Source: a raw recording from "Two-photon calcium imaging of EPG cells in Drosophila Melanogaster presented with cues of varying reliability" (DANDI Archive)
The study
The authors image EPG head-direction (compass) neurons in head-fixed Drosophila walking on an air-supported ball, with a visual stripe and/or wind as direction cues, to ask how cue reliability shapes the head-direction signal and how cues are combined and learned.

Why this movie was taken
It is one of many recordings with a closed-loop visual cue (moving with the fly's own turns) whose contrast changes every 200 s. Adult female, fly 13, 60D05/GCaMP7f; GCaMP7f brightens with calcium. The protocerebral bridge runs across the frame; each half maps the full circle of directions. Top: fluorescence, mean of 12 planes. Bottom: rise above each pixel's 20th percentile in this clip; leftover brain movement also shows there. 183 frames, about 0.33 s apart, 0 to 59.46 s, three volumes averaged per frame. Darkness until 19.8 s, then dim stripe. Ball heading: constant until about 12 s, net turn to about 237 degrees by 33 s, about 200 to 226 until 46.5 s, then 260 to 285. Rigid motion correction, smoothing, fixed contrast; possibly rotated or mirrored; scale not recorded. The clip was not chosen for its content and may be uneventful.

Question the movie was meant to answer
Where is calcium activity along the bridge over time, and how, if at all, does it relate to the fly's turning and the change of visual cue?

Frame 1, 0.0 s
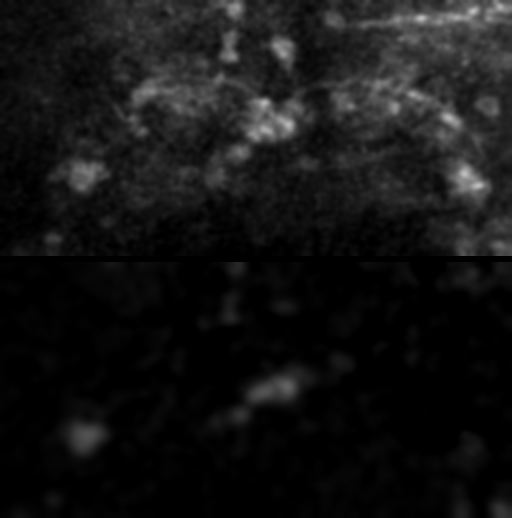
The compass here is built from EPG neurons, each of which receives input in one wedge of the ellipsoid body, outside this view, and sends an axon to one glomerulus of the protocerebral bridge. From other work, recurrent excitation and broad inhibition allow only one active "bump" on that ring. Because EPGs project to both halves of the bridge, the bump appears there twice, once per half. Turning signals shift the bump, and visual or wind inputs, through plastic inhibitory synapses from ring neurons, anchor it to the world. The experiment asks how well the bump holds and tracks heading in darkness, and whether a dim stripe, on from 19.8 s, changes that.

The fly is now in darkness with a steady ball heading, and the compass is already active. Calcium is raised above baseline at one outer end of the bridge and near the midline, extending slightly into the other half. This spacing fits a single heading represented once in each half, since the outer and inner ends of the map are neighbours on the circle. The opposite outer end is bright in raw GCaMP7f fluorescence but barely above its baseline, so that brightness may be resting or sustained signal. The rounded spots beside the bridge are probably EPG cell bodies.

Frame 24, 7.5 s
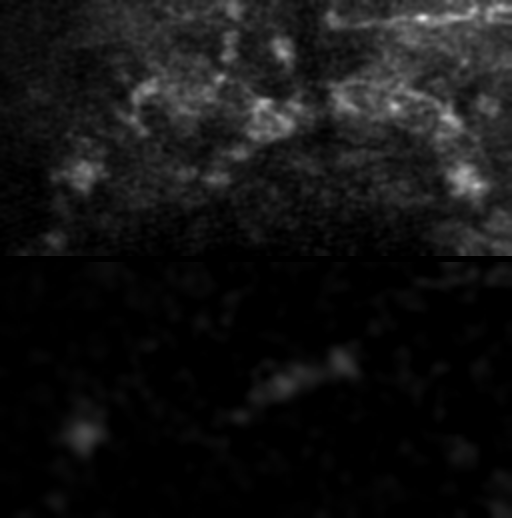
The compass keeps the same heading representation in darkness, but activity becomes weaker and redistributes slightly among neighbouring glomeruli. The midline activity fades and stretches across the midline, and from about 2.6 s calcium rises in an inner glomerulus of the opposite half, where it was barely raised at the start. The outer-end patch dims but stays where it was, so the second copy shows no clear matching shift. Averaged over both halves, the bump creeps by only about 15 degrees, well under half a glomerulus, so this is a small drift or a broadening rather than a step.

The ball heading stays within a degree, so a turn does not explain the change. Without a visual anchor, small imbalances or noise in the recurrent network could probably let the bump creep, with recurrent excitation sustaining it. A change in focal depth could contribute, but simple sideways brain movement is unlikely, because the structures stay in place while individual glomeruli change brightness differently.

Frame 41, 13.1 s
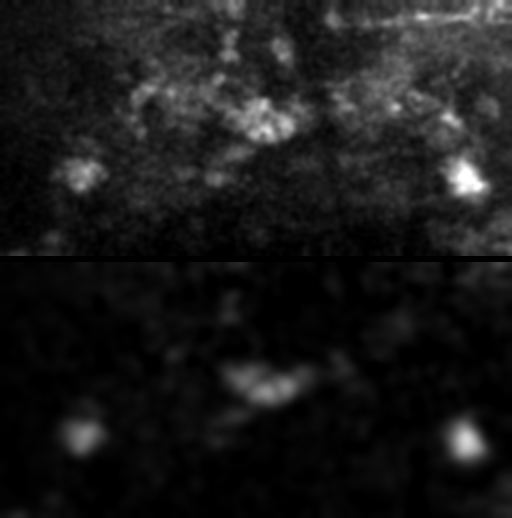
The compass abruptly strengthens and begins to shift as the fly starts turning, still in darkness. EPG activity barely changes until about 12 s. By 13.1 s, calcium has risen sharply at the previously quiet outer end of the bridge, while the inner activity in the opposite half brightens and spreads away from the midline. The inner glomerulus next to the brightened end's midline edge stays weak. Since each half wraps around the circle, these changes fit both copies of the bump moving the same way, one wrapping from inner to outer end. The other outer end also brightens modestly, so the bump has gained amplitude and has not yet cleanly moved.

In other work, turning engages PEN neurons, which push the bump around the ring, and EPG activity often rises with movement; both probably act here. The fine structure of the bridge also changes, so a small depth shift may contribute. The newly active outer end is clearly a responsive compass glomerulus, so its earlier brightness was not simply unresponsive background.

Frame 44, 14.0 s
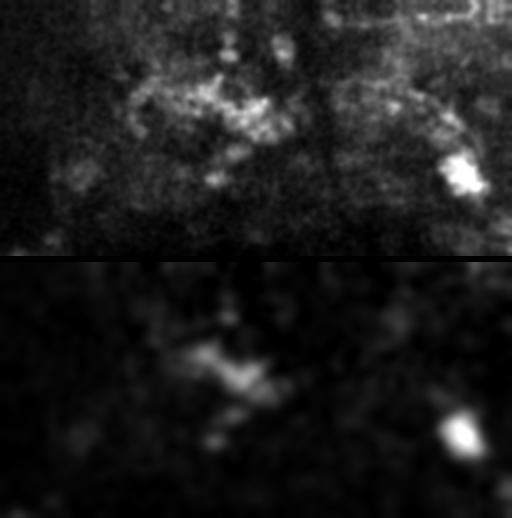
The compass now carries out the shift that had only begun at 13.1 s: both copies of the bump move the same way around the circle, still in darkness. Calcium fades steadily at the outer end that was active from the start and is almost at baseline by 14.0 s. In the same half, inner activity holds until about 13.4 s, then withdraws from the midline and spreads outward into the next glomerulus. In the other half, the outer end keeps brightening, with a faint extension toward the midline. This is the matched movement expected when each copy wraps around its half.

With no stripe, self-motion input probably drives the shift through PEN neurons, while shared inhibition silences the glomeruli left behind. GCaMP7f decay means firing there likely fell earlier than the calcium. A depth shift alone would not readily explain such coordinated change. Spots beside the inner glomeruli also brighten, perhaps neurites of newly active EPGs.

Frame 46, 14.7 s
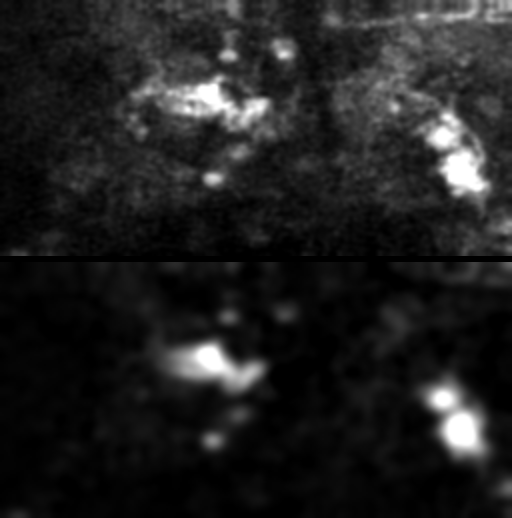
The compass bump advances by roughly one more glomerulus in both halves of the bridge, still in darkness, and grows stronger as it goes. In the half where the bump wrapped to the outer end, the next glomerulus toward the midline goes from barely active at 14.0 s to strongly active by 14.7 s, while the outer end stays bright. In the other half, the peak passes to the next glomerulus outward, and calcium nearest the midline fades to baseline. This stepwise recruitment of neighbours suggests a continuous slide around the ring rather than a jump.

Self-motion drive through PEN neurons probably excites the EPGs just ahead of the bump, while inhibition quiets those behind. The outer end's persistence may reflect slow GCaMP7f decay or a broad bump; display saturation could hide an early decline. Spots beside the bridge brighten too, consistent with cell bodies or neurites of newly recruited EPGs. The step, about 45 degrees in 0.7 s, outruns the turn: the ball heading rises at only about 25 degrees per second here, so the compass seems to advance more than twice as far as the fly turns.

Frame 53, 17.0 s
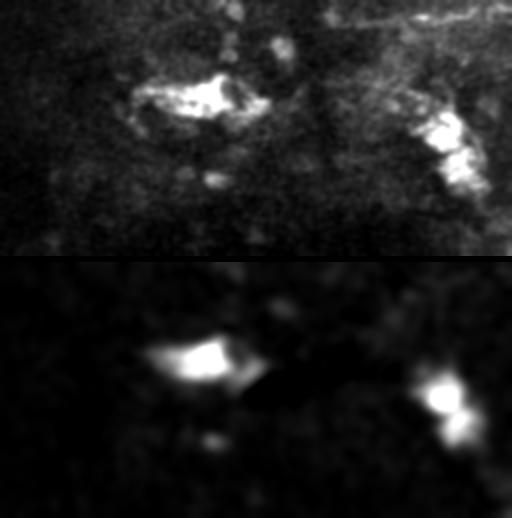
The compass bump keeps moving the same way around the ring in darkness, but far more slowly, shifting its weight by less than one glomerulus in 2.3 s. In the half where the bump wrapped, the two outermost glomeruli stay co-active. The outer end leads until about 15.7 s and then fades, while its neighbour toward the midline dips slightly at 16.3 s and dominates by 17.0 s. In the other half, calcium strengthens at the peak and spreads outward, while the glomerulus nearer the midline dims, a matching shift.

The outer end stays strong for more than a second, which now favours a broad bump with continued firing over slow GCaMP7f decay alone. The turn itself has ended: the ball heading peaks near 66 degrees at 15.0 s and is about 10 degrees lower by 16.5 s. The remaining forward creep therefore has no matching net turn and probably reflects drift of an unanchored network, or a late settling of the bump, with recurrent excitation holding it between neighbouring positions. Two spots beside the inner glomeruli fade too, consistent with neurites or cell bodies of EPGs being left behind, though a depth shift could contribute.

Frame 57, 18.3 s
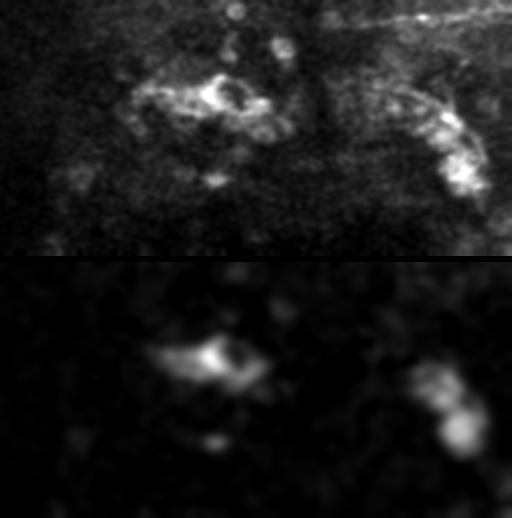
The compass bump weakens in both halves of the bridge and slips back by a fraction of a glomerulus, still in darkness, so the slow advance seen up to 17.0 s is not held. In the half where the bump wrapped, calcium falls mainly in the second glomerulus between 17.3 and 18.0 s. The outermost one stays bright until 18.0 s, takes over the lead, then dims too. In the other half, the outward part fades most while the midline-side edge persists and spreads slightly, the same backward direction around the ring.

The shift comes mostly from unequal loss rather than strong new recruitment. The recorded heading goes back by only a few degrees here, so a small counter-turn could account for part of it and drift of an unanchored network for the rest. The lower amplitude fits the near absence of turning, with GCaMP7f decay smoothing the fall in firing. Fine structure also appears near the midline, so a depth shift may contribute. The stripe is not yet on, so it cannot be the cause.

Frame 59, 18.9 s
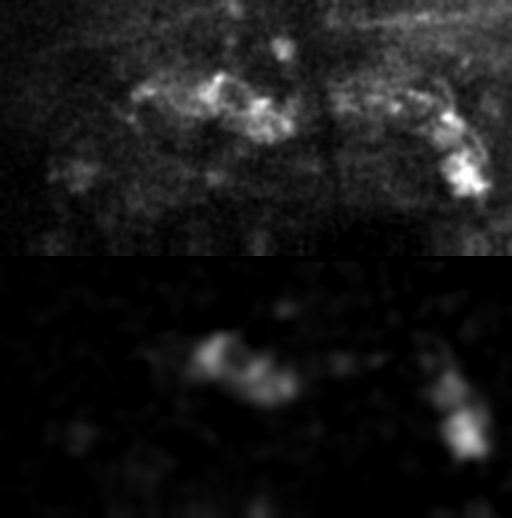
The compass bump keeps slipping back around the ring in darkness, and it now recruits glomeruli on the returning side rather than only losing activity behind. In the half where the bump had been moving outward, calcium drains from the outer part and the peak weakens, while the glomerulus nearer the midline rises faintly at 18.6 s and clearly by 18.9 s. In the other half, the second glomerulus shrinks and the outermost stays strong. A faint rise also appears beside the midline there, as expected if this copy is starting to wrap back.

This matched movement, about one glomerulus in 0.6 s, looks more like a true reversal than the uneven fading seen at 18.3 s. The recorded heading, however, is the same at 18.0 and 19.5 s, so no lasting counter-turn drives it. A turn made and undone between those samples, or a brief excursion of an unanchored network, remains possible. Several spots above and below the bridge dim sharply at the same moment, so a depth shift probably exaggerates it. The stripe is still off.

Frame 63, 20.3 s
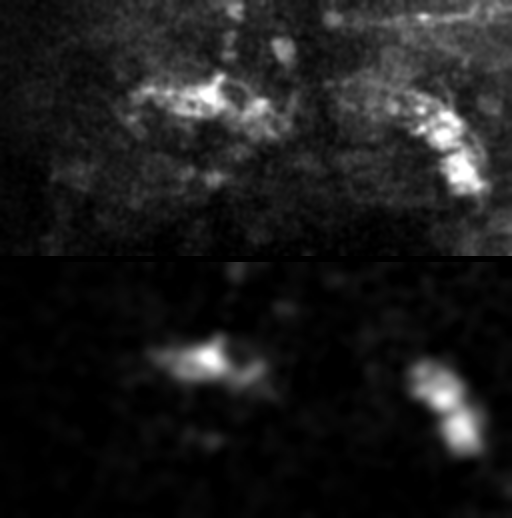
The compass bump rebounds from its brief slip and regains the position it held at about 17 s, starting before the stripe appears at 19.8 s. In the half where the bump wrapped, the second glomerulus recovers by 19.3 s, changes little until 19.9 s, then brightens sharply by 20.3 s and spreads toward the midline, while the outermost stays strong. In the other half, the peak strengthens and extends outward as the glomerulus nearer the midline progressively fades. Both copies therefore shift the same way and gain amplitude.

The first part of the rebound comes while the recorded heading is flat, so it is probably the bump settling back after a short excursion. The second part coincides with the fly starting to turn again between 19.5 and 21.0 s, when PEN drive probably pushes the bump forward and inhibition quiets the glomeruli behind. The stripe cannot have started the recovery. Its onset and the renewed turn nearly coincide, so either could contribute to the strengthening by 20.3 s. The faint midline rise at 18.9 s was gone by 19.3 s, so it was weak evidence for wrapping back, and the reversal was at most brief.

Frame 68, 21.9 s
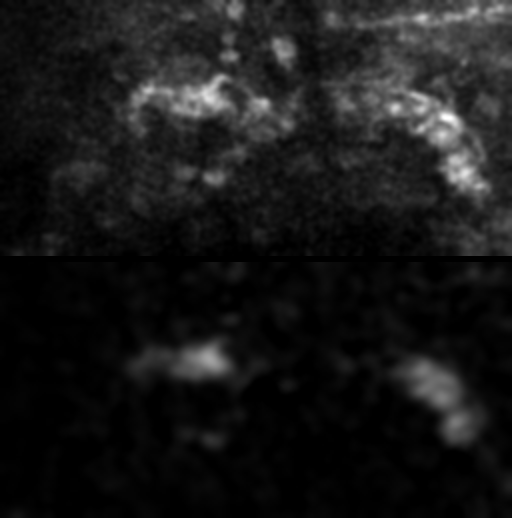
The compass bump loses amplitude in both halves of the bridge but keeps creeping forward around the ring, now with the dim stripe on. In the half where the bump wrapped, the outermost glomerulus starts to dim by 20.6 s while its neighbour holds until then. By 20.9 s both have fallen, and from 21.2 s the remaining calcium is weighted toward the midline side. In the other half, the peak dims, the glomerulus nearer the midline drops to near baseline by 21.9 s, and weak activity extends outward. The match between halves points to a real shift of less than one glomerulus, mostly by faster loss at the trailing side.

This direction fits the fly's continuing net turn. The lower amplitude probably reflects weaker movement drive, smoothed by GCaMP7f decay, although stripe-driven ring-neuron inhibition could contribute, as could a small depth shift. The strengthening at 20.3 s was brief, so it gives no evidence of a sustained boost from the stripe.

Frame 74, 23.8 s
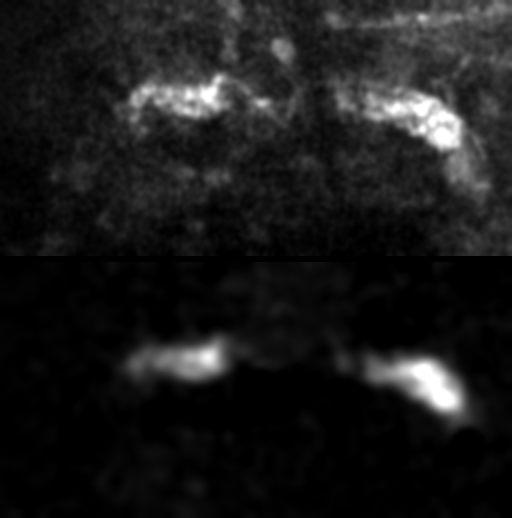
The compass bump first regains amplitude almost in place, then moves forward around the ring, now with the dim stripe on. From 21.9 to about 22.9 s, calcium rises in the glomeruli already active in both halves while the outermost one persists. After 23.2 s, in the half where the bump wrapped, activity spreads quickly toward the midline. The second glomerulus and its midline-side neighbour become very bright, and the outermost falls to baseline by 23.8 s. In the other half, the outer part strengthens while the old peak stops growing, a weaker matching shift.

The direction fits the fly's continuing net turn, so PEN drive ahead of the bump and inhibition behind it probably act together; stripe input could add, but cannot be separated here. The unequal gain between halves may partly reflect a depth shift, since spots and midline structure fade too, but depth alone would not easily produce the matched advance.

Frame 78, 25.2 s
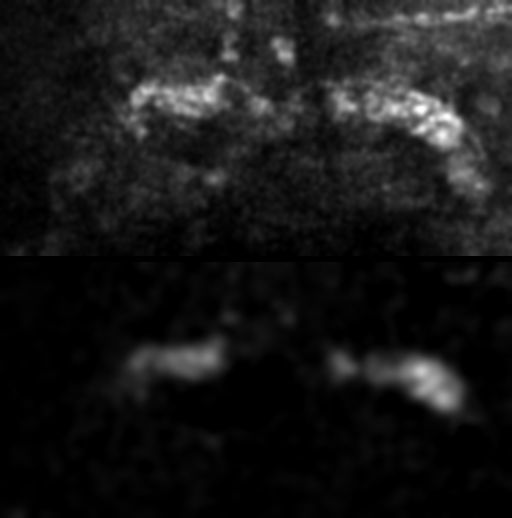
The compass bump loses much of its amplitude while nearly holding its place, so the fast advance that ended at 23.8 s has stalled. Calcium falls in both halves of the bridge, mostly by 24.5 s, then again by 25.2 s. In the half where the bump wrapped, the second glomerulus and its midline-side neighbour stay dominant, trading the lead without a lasting shift, and the outermost remains near baseline. In the other half, activity dims and evens out along the same stretch.

The fly has stopped its net turn: the ball heading goes from about 142 to 137 degrees between 24.0 and 25.5 s. PEN drive has therefore probably eased, leaving recurrent excitation to sustain a weaker bump at the new heading, with GCaMP7f decay smoothing the drop. In other work, EPG bump intensity rises with turning speed (PMC5440168), so the pause explains the fall without any need for stripe-driven inhibition.

An inner glomerulus beside the midline, ahead of the wrapped bump, gains weak activity by 24.2 s and keeps it. This may be broadening, but the other half shows only a faint outward tail, and nearby structures sharpen too, so a depth shift may contribute.

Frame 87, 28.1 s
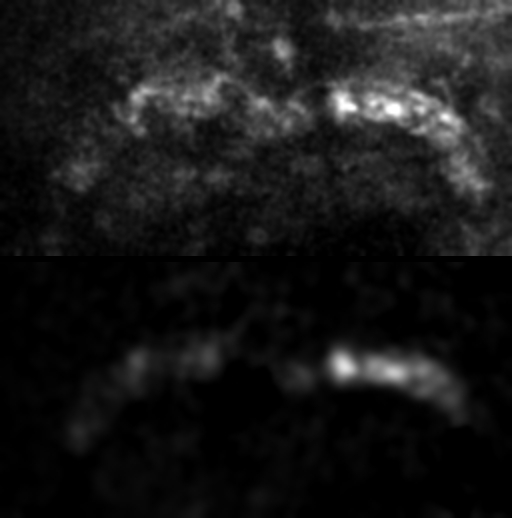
The compass bump resumes its forward slide around the ring after dimming nearly in place. EPG calcium falls in both halves of the bridge by 26.1 s and partly recovers by 26.8 s. From 27.1 s, in the half where the bump wrapped, activity shifts toward the midline: the inner glomerulus leads by 27.4 s, it and its outer neighbour are strong by 28.1 s, and the older peak fades progressively. In the other half, the former peak weakens and faint activity extends to the outer end, a matching but much weaker shift.

The direction fits the fly's turning, which resumes here, so PEN drive probably excites EPGs ahead while inhibition quiets those behind. The inner glomerulus that was weakly active from 24.2 s now becomes the peak, so that signal was probably the bump's leading edge. A weak rise still closer to the midline appears together with the faint activity at the opposite outer end, half a bridge away, so the two are probably the leading edges of the two copies, and neither has yet wrapped. The unequal strength of the copies may partly reflect a depth shift. The dim stripe has been on throughout, so its contribution cannot be separated from self-motion.

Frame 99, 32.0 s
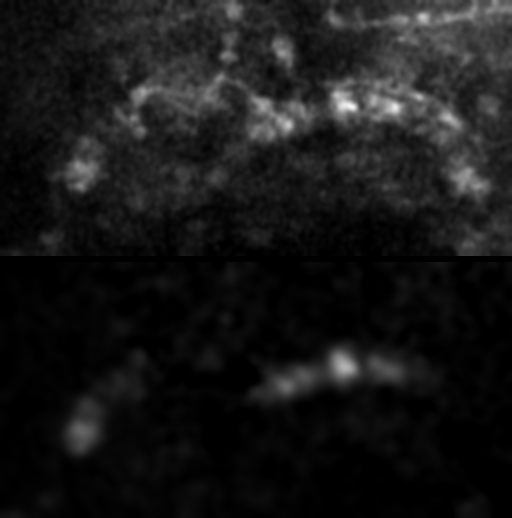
The compass bump keeps sliding forward, and each copy now reaches the end of its half of the bridge: one at the midline, the other at the opposite outer end. EPG calcium dims broadly in the half that wrapped earlier by 30.1 s, then drains mainly from its outer glomeruli. The inner glomerulus stays dominant, leaving little beyond its neighbour by 31.4 s. Meanwhile the opposite outer end strengthens from 30.7 s as activity behind it fades, and glomeruli at the midline rise together with it. Those two sites lie half a bridge apart, so they are the two copies of one heading and the next wrap has not clearly begun.

The advance is gradual, mostly replacement of trailing by leading activity, as expected if modest PEN drive and inhibition act together during the continuing net turn. A small depth shift may contribute, since fine structures sharpen.

The pattern now resembles that at 0 s: the bump has travelled about 325 degrees, most of the circle, while the fly has turned only about 220. Roughly 200 degrees of that travel came after the stripe appeared, so the compass is running ahead of the ball heading even with the dim stripe on.

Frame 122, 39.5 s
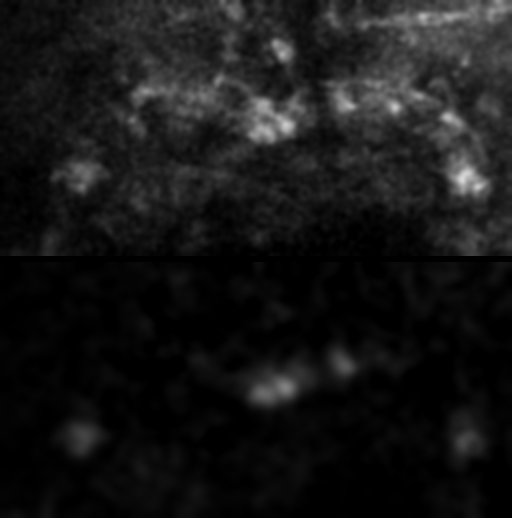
The compass bump reaches its starting position, begins to wrap, slips slightly back and then fades with the heading kept in place. At 33.3 to 33.7 s, EPG activity appears at the outer end of the half that wrapped in darkness and spreads outward from the midline in the other half, while the inner glomeruli and the opposite outer end stay active. The bump thus straddles the wrap point, one full circle after the start, although the fly has turned only about 237 degrees. By about 34.6 s the bump has moved back by half a glomerulus, matching a recorded counter-turn of 33 degrees.

Calcium then falls in both halves, close to baseline by 35.9 s and weakest at about 36.9 s, although bridge structures remain visible, so defocus alone is unlikely. The heading is steady within about a degree from 34.5 to 39.0 s, so the fly has stopped turning and probably paused. Bump strength here is about what it was during the motionless first 12 s, so this is a low resting bump rather than a lost one. Weak activity persists at one outer end and the midline throughout, so recurrent excitation probably holds the heading, perhaps helped by the dim stripe. Activity brightens again at 39.5 s, with both outer ends and the glomeruli flanking the midline active.

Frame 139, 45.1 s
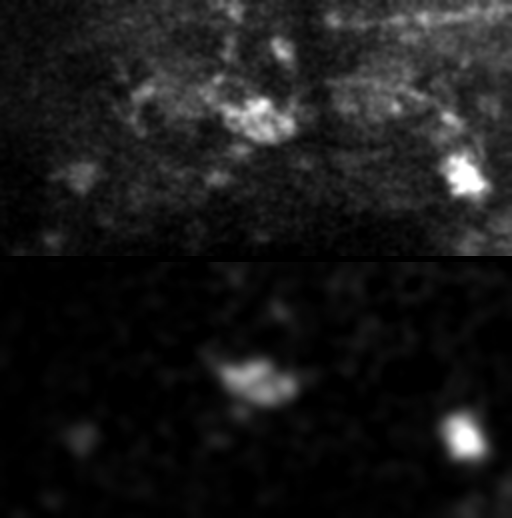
The compass bump settles back near its resting position, then moves forward by about one and a half glomeruli, carrying both copies across their wrap points again. By 40.5 s, calcium has nearly vanished at the outer end of the half that wrapped earlier and risen at its inner glomerulus. That outer end returns at 41.8 s, dips, then surges between 43.1 and 44.1 s, while its inner glomerulus fades to baseline. In the other half, the outer end dims and inner activity thins near the midline, strengthens and spreads outward.

This repeats the sequence seen in darkness around 14 s, including brightening of probable neurites nearby. Renewed PEN drive and walking probably explain the shift and higher amplitude. The ball heading rises from about 198 to 226 degrees, the right direction but only 28 degrees, while the bump moves about 75. As in darkness, the bump advances more than twice as far as the fly turns, which suggests an exaggerated turning drive more than random drift. The dim stripe clearly does not hold the bump rigidly.

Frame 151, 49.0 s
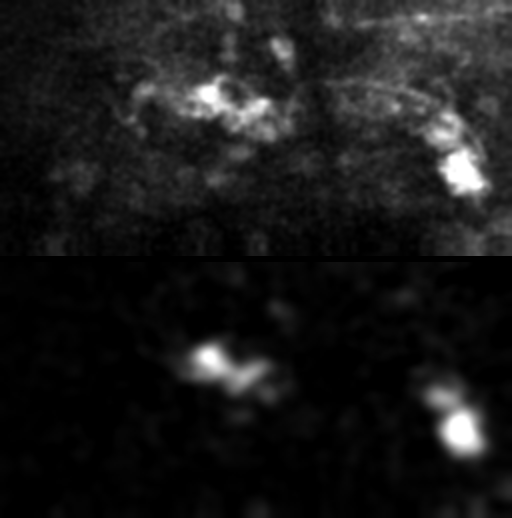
The compass bump first weakens and slips back by just over half a glomerulus, then moves forward by more than one glomerulus in both halves of the bridge. EPG calcium falls until about 47.0 s, draining mainly from the outward side of the inner activity as the midline side rises slightly. This backward shift of about 30 degrees goes with a recorded counter-turn, from 226 to 208 degrees. Activity recovers from 47.7 s. At 48.4 s the next glomerulus outward lights up; by 49.0 s it is the peak, while activity nearest the midline fades. In the half that wrapped, the second glomerulus is barely raised at 48.4 s and clear by 49.0 s, beside a still-strong outermost one. The weak signal at the opposite outer end disappears, as expected for the trailing edge.

The ball heading has already stepped up to 260 degrees at 48.0 s, when the bump has only begun to move, so the advance trails the turn by somewhat under a second. GCaMP7f rise time and building PEN drive could both add to that lag, and heading sampled every 1.5 s limits its precision. The fast advance and higher amplitude are what PEN drive should produce; the stripe's share cannot be separated.

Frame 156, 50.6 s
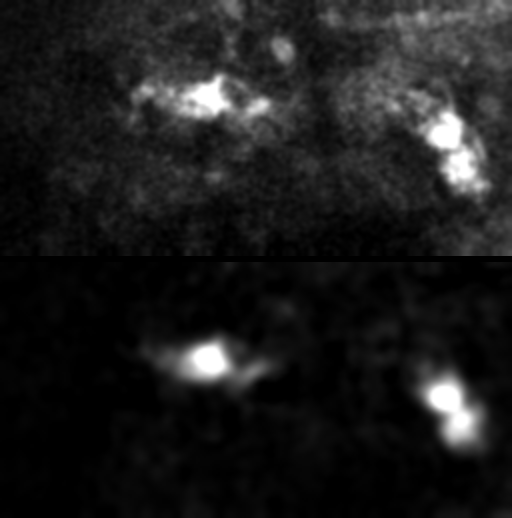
The compass bump holds almost still for about 0.7 s, then moves forward again by less than one glomerulus while gaining amplitude. In the half that wrapped, the outermost glomerulus leads through 49.7 s with its midline-side neighbour only weakly active. That neighbour rises from 50.0 s, draws level by 50.3 s and dominates by 50.6 s, while the outermost dims only modestly. In the other half, calcium strengthens at the existing peak and spreads outward, and activity nearer the midline fades, so both copies shift the same way.

Recruitment ahead outpaces loss behind, probably because PEN drive excites the leading EPGs while inhibition and GCaMP7f decay clear the trailing ones more slowly. Together with the step at 48.4 to 49.0 s, the bump has moved about two glomeruli, roughly 95 degrees, against a heading change of about 77 degrees by 51.0 s. The ball heading is still rising, from 271 to 285 degrees, during this second step, so continued turning can account for it without a late catch-up of the network.

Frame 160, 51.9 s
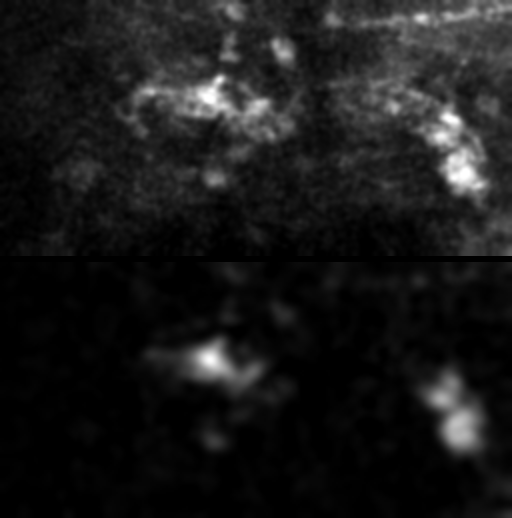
The compass bump stops advancing, holds its place until about 51.3 s, then loses amplitude and slips back by a fraction of a glomerulus. In the half that wrapped, calcium in the second glomerulus falls sharply at 51.6 s while the outermost stays bright and takes the lead; by 51.9 s both have dimmed. In the other half, the peak fades and its outward tail thins while the midline-side arm persists, the same backward direction around the ring.

As at 18.3 s in darkness, the shift comes from unequal loss at the leading side rather than new recruitment, now with the dim stripe on. Here the slip, about 15 degrees, matches a counter-turn of similar size, as the ball heading falls from 285 toward 271 degrees. The forward turning drive through PEN neurons has therefore probably ended, leaving recurrent excitation to hold a weaker bump, with GCaMP7f decay smoothing the drop. Bridge texture and nearby spots sharpen from 51.6 s, so a depth shift may add to the dimming.

